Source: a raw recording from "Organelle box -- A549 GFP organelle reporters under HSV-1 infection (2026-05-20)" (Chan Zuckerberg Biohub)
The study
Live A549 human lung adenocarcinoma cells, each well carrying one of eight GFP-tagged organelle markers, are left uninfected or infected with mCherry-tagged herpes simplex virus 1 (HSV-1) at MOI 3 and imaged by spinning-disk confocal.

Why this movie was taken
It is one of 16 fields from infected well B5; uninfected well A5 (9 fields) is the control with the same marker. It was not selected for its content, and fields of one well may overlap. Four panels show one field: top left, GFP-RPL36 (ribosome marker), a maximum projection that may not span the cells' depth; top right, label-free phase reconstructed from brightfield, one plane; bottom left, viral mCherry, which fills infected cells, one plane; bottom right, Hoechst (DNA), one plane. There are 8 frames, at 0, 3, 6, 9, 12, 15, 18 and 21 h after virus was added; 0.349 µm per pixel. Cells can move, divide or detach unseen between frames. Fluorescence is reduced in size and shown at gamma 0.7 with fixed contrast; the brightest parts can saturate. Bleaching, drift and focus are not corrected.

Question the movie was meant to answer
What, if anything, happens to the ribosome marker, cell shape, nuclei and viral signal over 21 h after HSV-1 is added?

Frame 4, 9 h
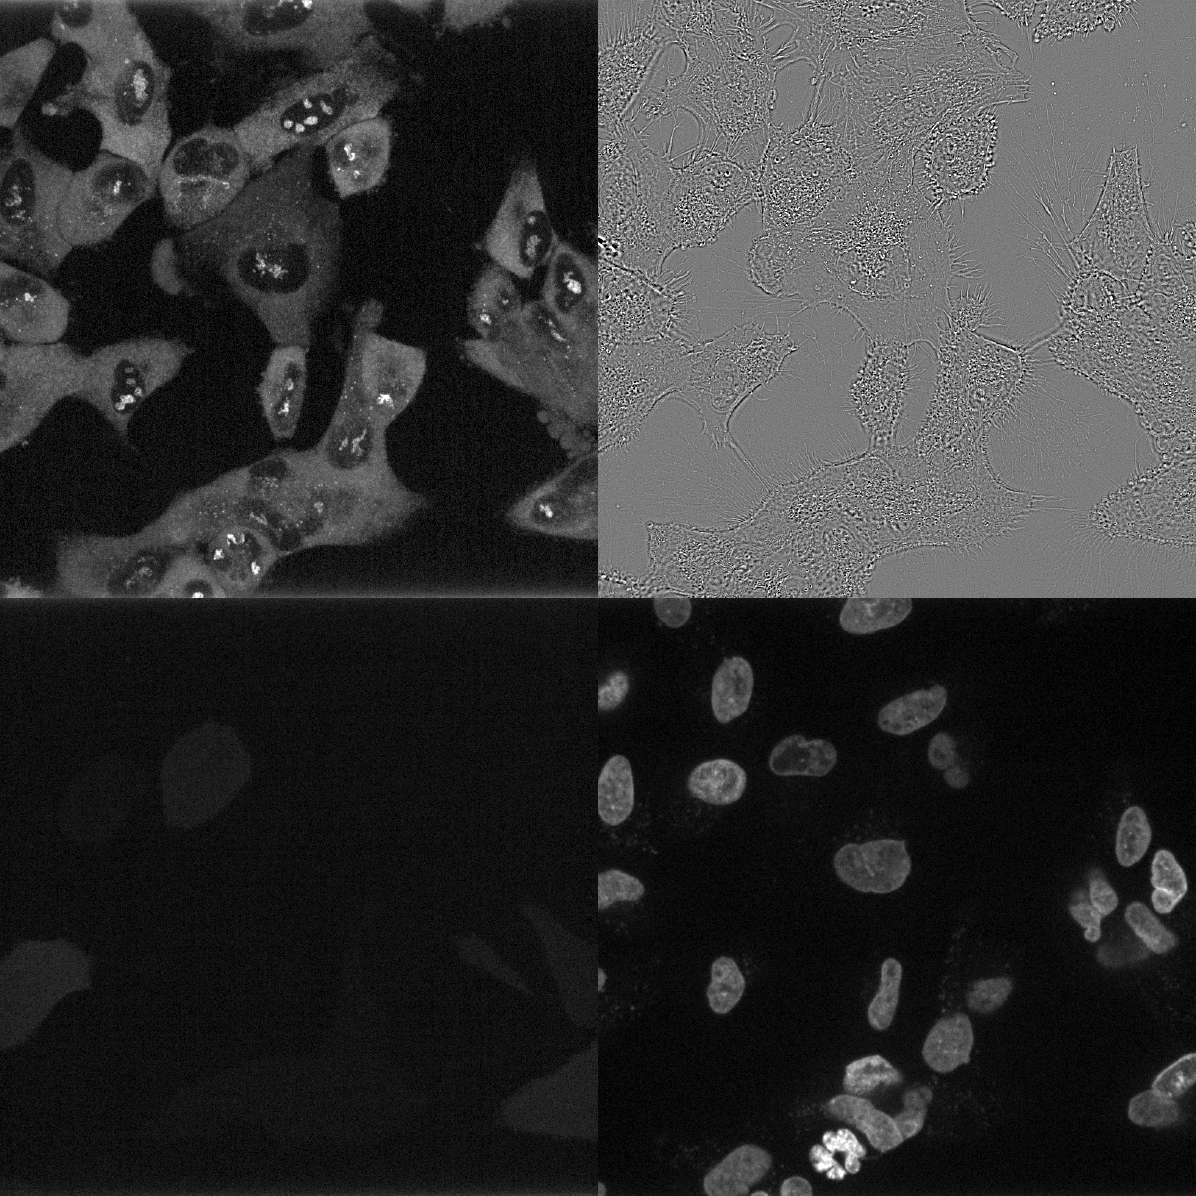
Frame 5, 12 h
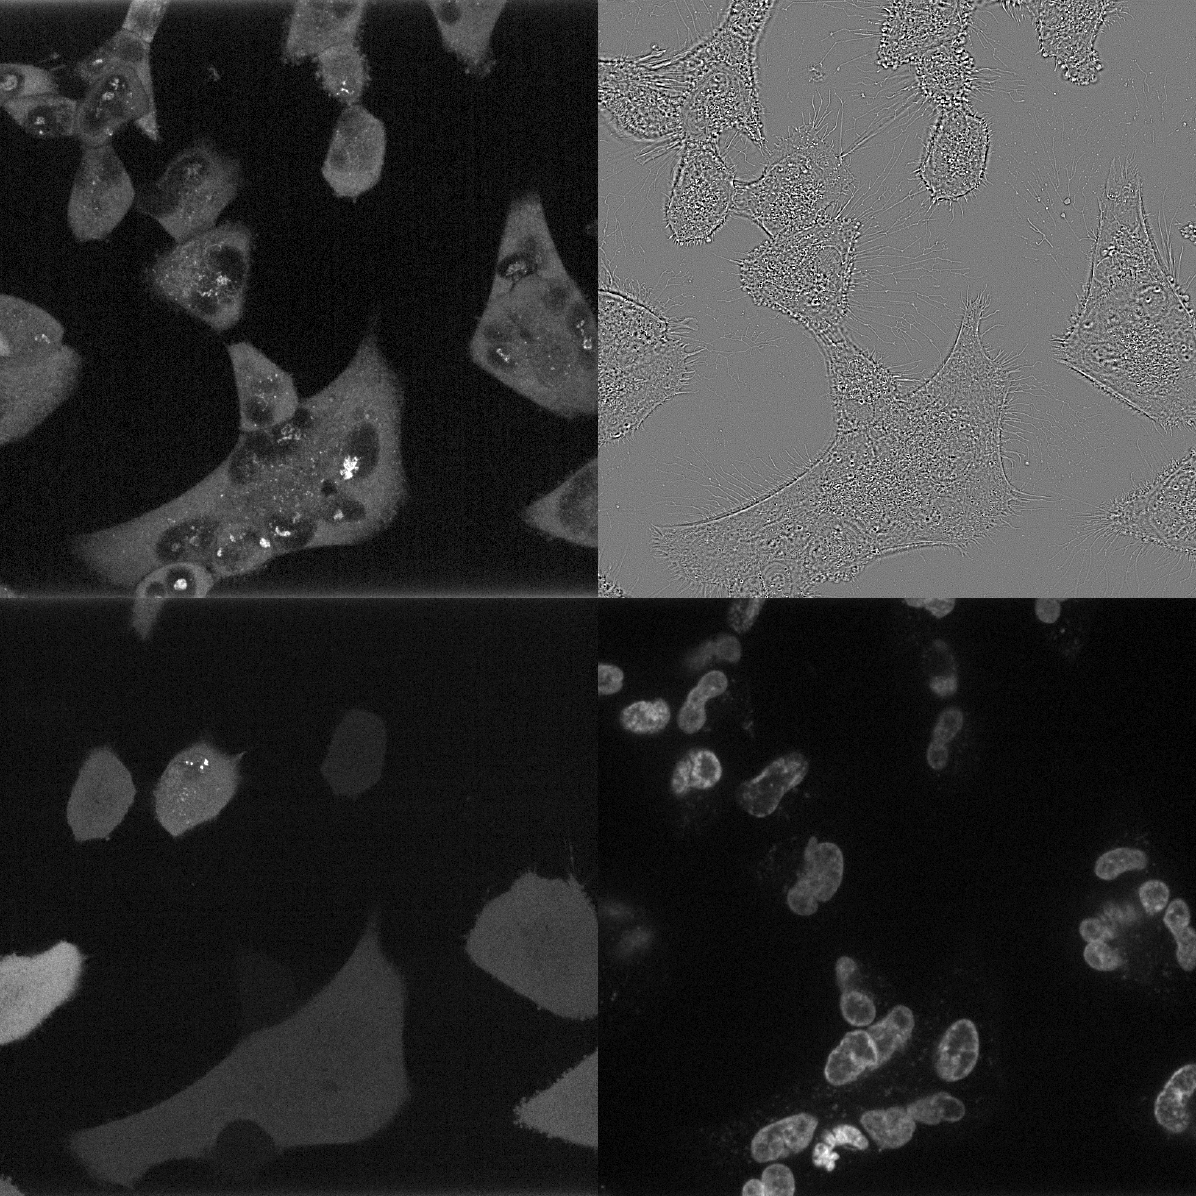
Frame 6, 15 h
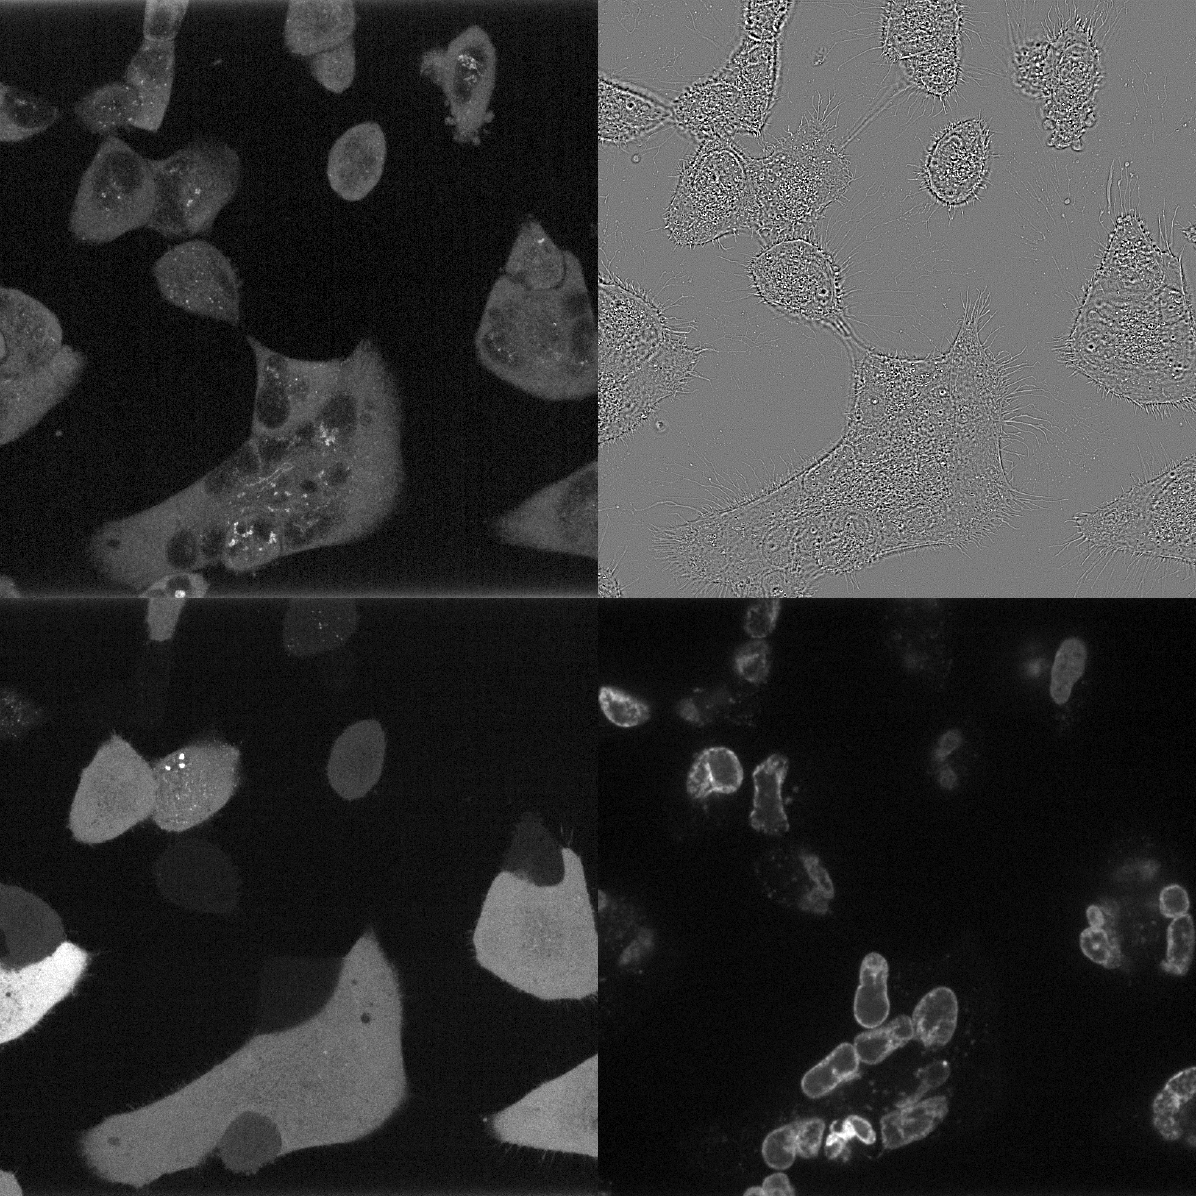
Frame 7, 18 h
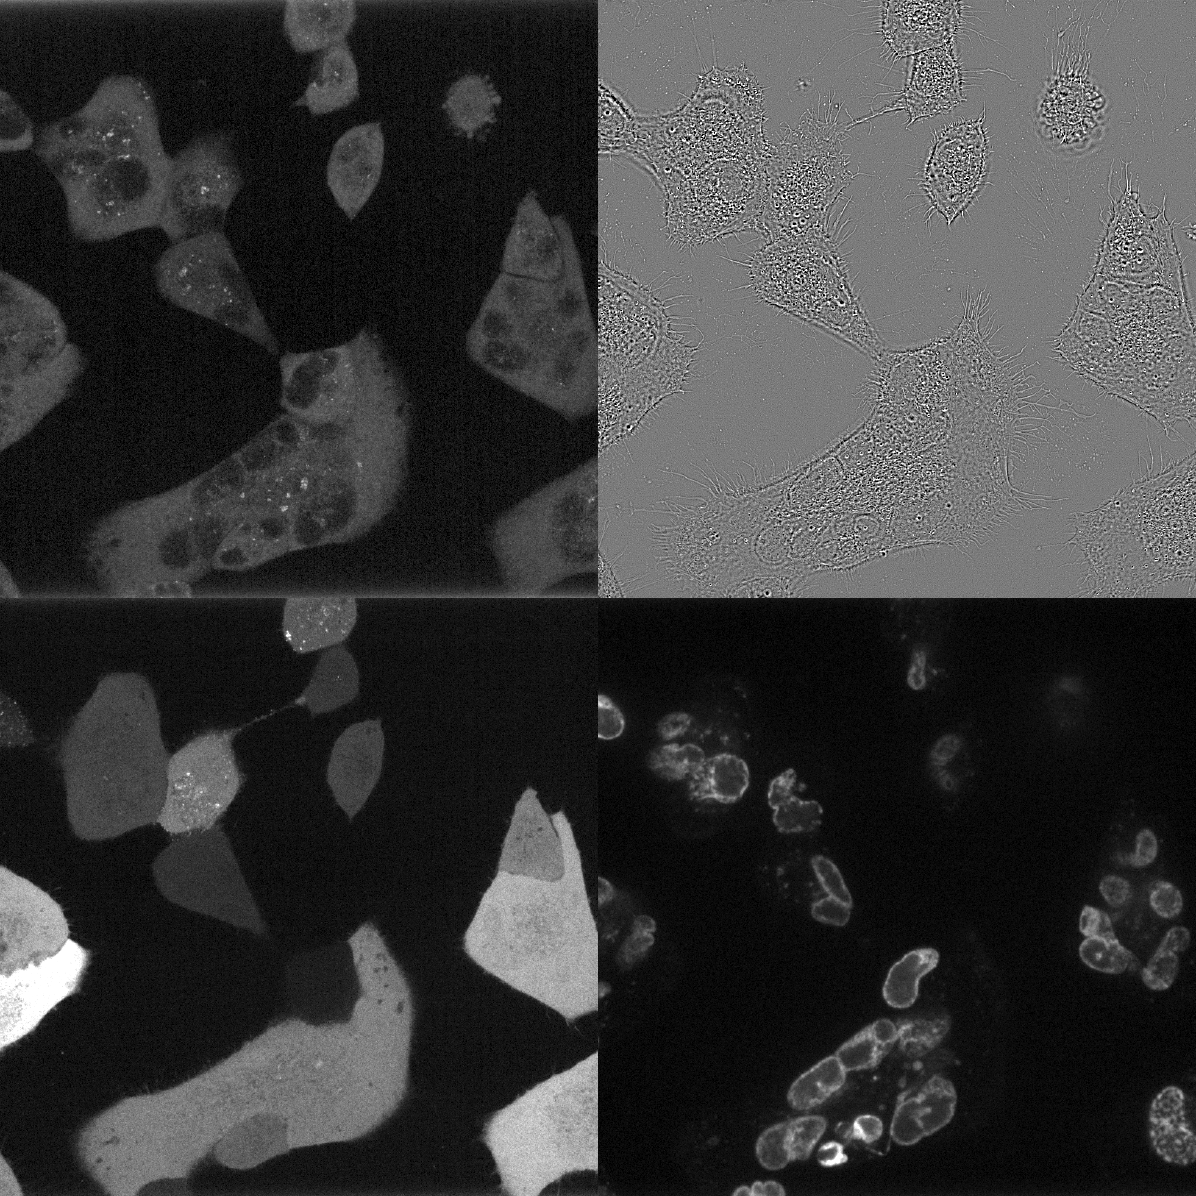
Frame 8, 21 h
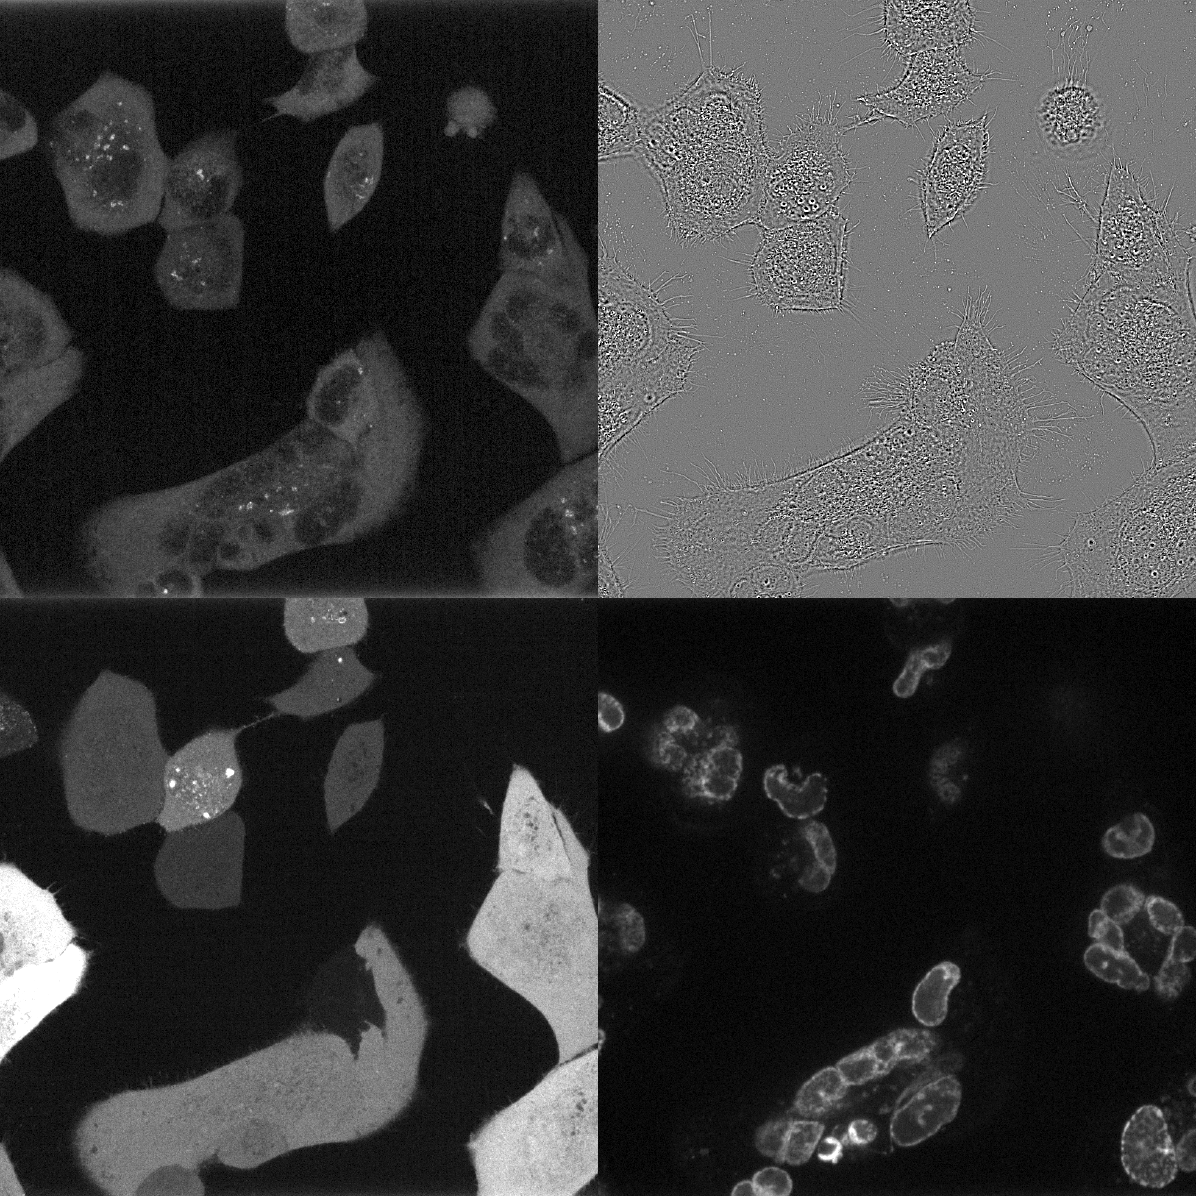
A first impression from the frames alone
RPL36 leaves compact nucleoli, appears as threads between syncytial nuclei, then becomes scattered puncta. Seen: at 12 h this fused body still has compact RPL36-rich nucleoli. At 15 h they are mostly gone and bright RPL36 threads lie between the nuclei. By 18 and 21 h only puncta remain, while cytoplasmic RPL36 persists. Known: HSV-1 remodels nucleoli, and ribosomal proteins can enter infection-induced nuclear domains, but inter-nuclear threads are not an obvious form of either. The earlier check found a similar fibrous-then-punctate pattern in another infected field. Inference: unassembled ribosomal protein or pre-ribosomes may leave the nucleolus and collect on membranes or filaments, or in aggregates. The GFP tag itself could promote this, and the projection could place intranuclear structures between nuclei.

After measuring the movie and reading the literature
Ribosome marker briefly forms threads in some infected cells
In a minority of herpes-infected lung cells (about 9 of roughly 80 cell bodies, counted by eye in four fields of one well), a fluorescent ribosomal protein shows thin threads or nets in the cytoplasm, which were not seen in two uninfected fields; what the threads are, and what makes them, was not tested.

Several checks limit this finding. My automatic thread counter missed a net plain to the eye, and a masked tile test failed to sample threads at all. What follows about presence and absence is unblinded viewing. No marker for mitochondria, ER or filaments exists here, so the identity of the threads cannot be tested.

Uninfected cells keep GFP-RPL36 in compact nucleoli and smooth cytoplasm for 21 h. In infected cells two things change.

First, nucleoli lose RPL36. In the lower syncytium compact nuclear excess falls about eightfold from 12 to 18 h, diffuse cytoplasm by about 13%; controls do not lose it. This is expected from known nucleolar disruption and from the paper nearest to this, PMC12204162, where ribosomal proteins join nuclear aggregates.

Second, some infected cells briefly show cytoplasmic threads. At 15 h the main syncytium has a double line about 12 µm long with a hairpin end, nearly five noise SD above background. By eye, about 9 of roughly 80 infected bodies show clear threads or nets at some time (about 4 of 78 at 12 h, 3 of 70 at 15 h), in all four infected fields, against 0 of about 60 control cells. All infected fields are one well and all controls another, so infection and well cannot be separated.

The first reader joined the two changes. One body argues against that: in B_5_6 the net is at full strength while nucleoli are as bright as 3 h before. Small puncta also precede threads in the main field, structured cytoplasmic signal does not rise as nucleoli fade, and many bodies have clumps with no thread seen. Threads followed by clumps were seen in 4 of about 9 bodies; conversion is inferred. One line in B_5_13 does run onto a nucleus, so a nuclear source is not excluded.

Could processing create this? A maximum projection can stack a line over or beside a nucleus, so height and contact with nuclei are unknown. It is unlikely to make wide nets over bright cytoplasm. Gamma and reduction can change contrast and width, but controls share both. Late clumps often appear in the Hoechst channel too, as some control puncta do, and may be autofluorescent.

The shape and timing resemble elongated, branched mitochondria in HSV-1 infection; a preprint reports the opposite trend in fusion, and the mitochondrial change is general while threads are rare. I give 70% to some existing system and 35% to mitochondria or their ER contacts. No source paper exists. What remains new is only the thread pattern of this tagged protein in a minority of cells. Mitochondrial, ER and vimentin or keratin markers at 10-15 min steps, with GFP alone and untagged RPL36, would decide it.

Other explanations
(a) Intermediate filaments carrying ribosomal protein: FOR cage-like lines round nuclear lobes and a straight bundle in 1 cell at 21 h; AGAINST hairpins and an end-loop; no marker. 20%.
(b) ER, Golgi or endosomal tubules apart from mitochondria: FOR ribosomes bind ER, lines follow nuclei; AGAINST few discrete threads in some cells. 15%.
(c) RPL36 leaves the nucleolus and itself forms threads, then puncta: FOR order in the main body; in B_5_13 at 12 h one line runs from between nuclei onto a nucleus with nucleolar filigree, which projection cannot separate; AGAINST unchanged nucleoli in B_5_6, early puncta, no matching gain. 12%.
(d) Autofluorescence: puncta 45% (Hoechst-channel counterpart, weaker version in controls); threads 10% (no Hoechst or mCherry counterpart seen, but only a handful of thread objects measured).
(e) Intranuclear strands put between nuclei by projection: 5-8%; against, wide nets over GFP-bright cytoplasm away from nuclei.
(f) Well effect rather than infection: 10%; only one well each.
(g) Bleed-through, splice or drift: 2%; Hoechst-bright nuclei are dark in GFP.

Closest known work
NEAREST, opened: PMC12204162. HSV-1 moves six tagged ribosomal proteins and nucleolar biogenesis factors into nuclear VICE domains by 8 h, cytoplasmic signal remaining. Same: redistribution with a persisting cytoplasmic pool. Differs: nuclear aggregates, fibroblasts; passages read mention no cytoplasmic threads. Left as new: only the cytoplasmic thread or net pattern of GFP-RPL36, in a minority of cells.
PMC11045090 (opened): thin elongated perinuclear mitochondria at 8-12 h; shape and timing alike, no ribosomal protein.
PMC9262197 (opened): elongated branched mitochondria; differs likewise.
PMC13585023 (opened, preprint): perinuclear clustering but inhibited fusion; partly against.
PMC3019417 (abstract only): nucleolin, fibrillarin, B23, UBF and RNA polymerase I redistribute; covers the nucleolar part.
PMC7939456 (abstract only): GFP-Mx1 on intermediate filaments; different protein, no HSV-1.
The searches reach only open papers' titles and abstracts.

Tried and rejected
Ridge counting: missed the visible positive; some infected and control tiles it chose were cell edges; not used. Masked shuffled tiles: too few infected tiles and none with threads; not used, no unblinding made. Last image call returned no pictures; 15 h counts for B_5_11 and B_5_6 use checks. Whole-field puncta density did not separate infected from control: controls start high and fall. Summed punctate excess per cytoplasmic px at 21 h was 0.06-0.24 infected and 0.04-0.045 control, but infected fields also started high at 0 h (0.29-0.39), so it did not rise from 0 h. GFP-Hoechst correlation does not identify threads. mCherry shows no excess at puncta beyond scatter. Phase does not resolve threads. Literature searches for ribosomal protein on threads, filaments or mitochondria in HSV-1 found none.

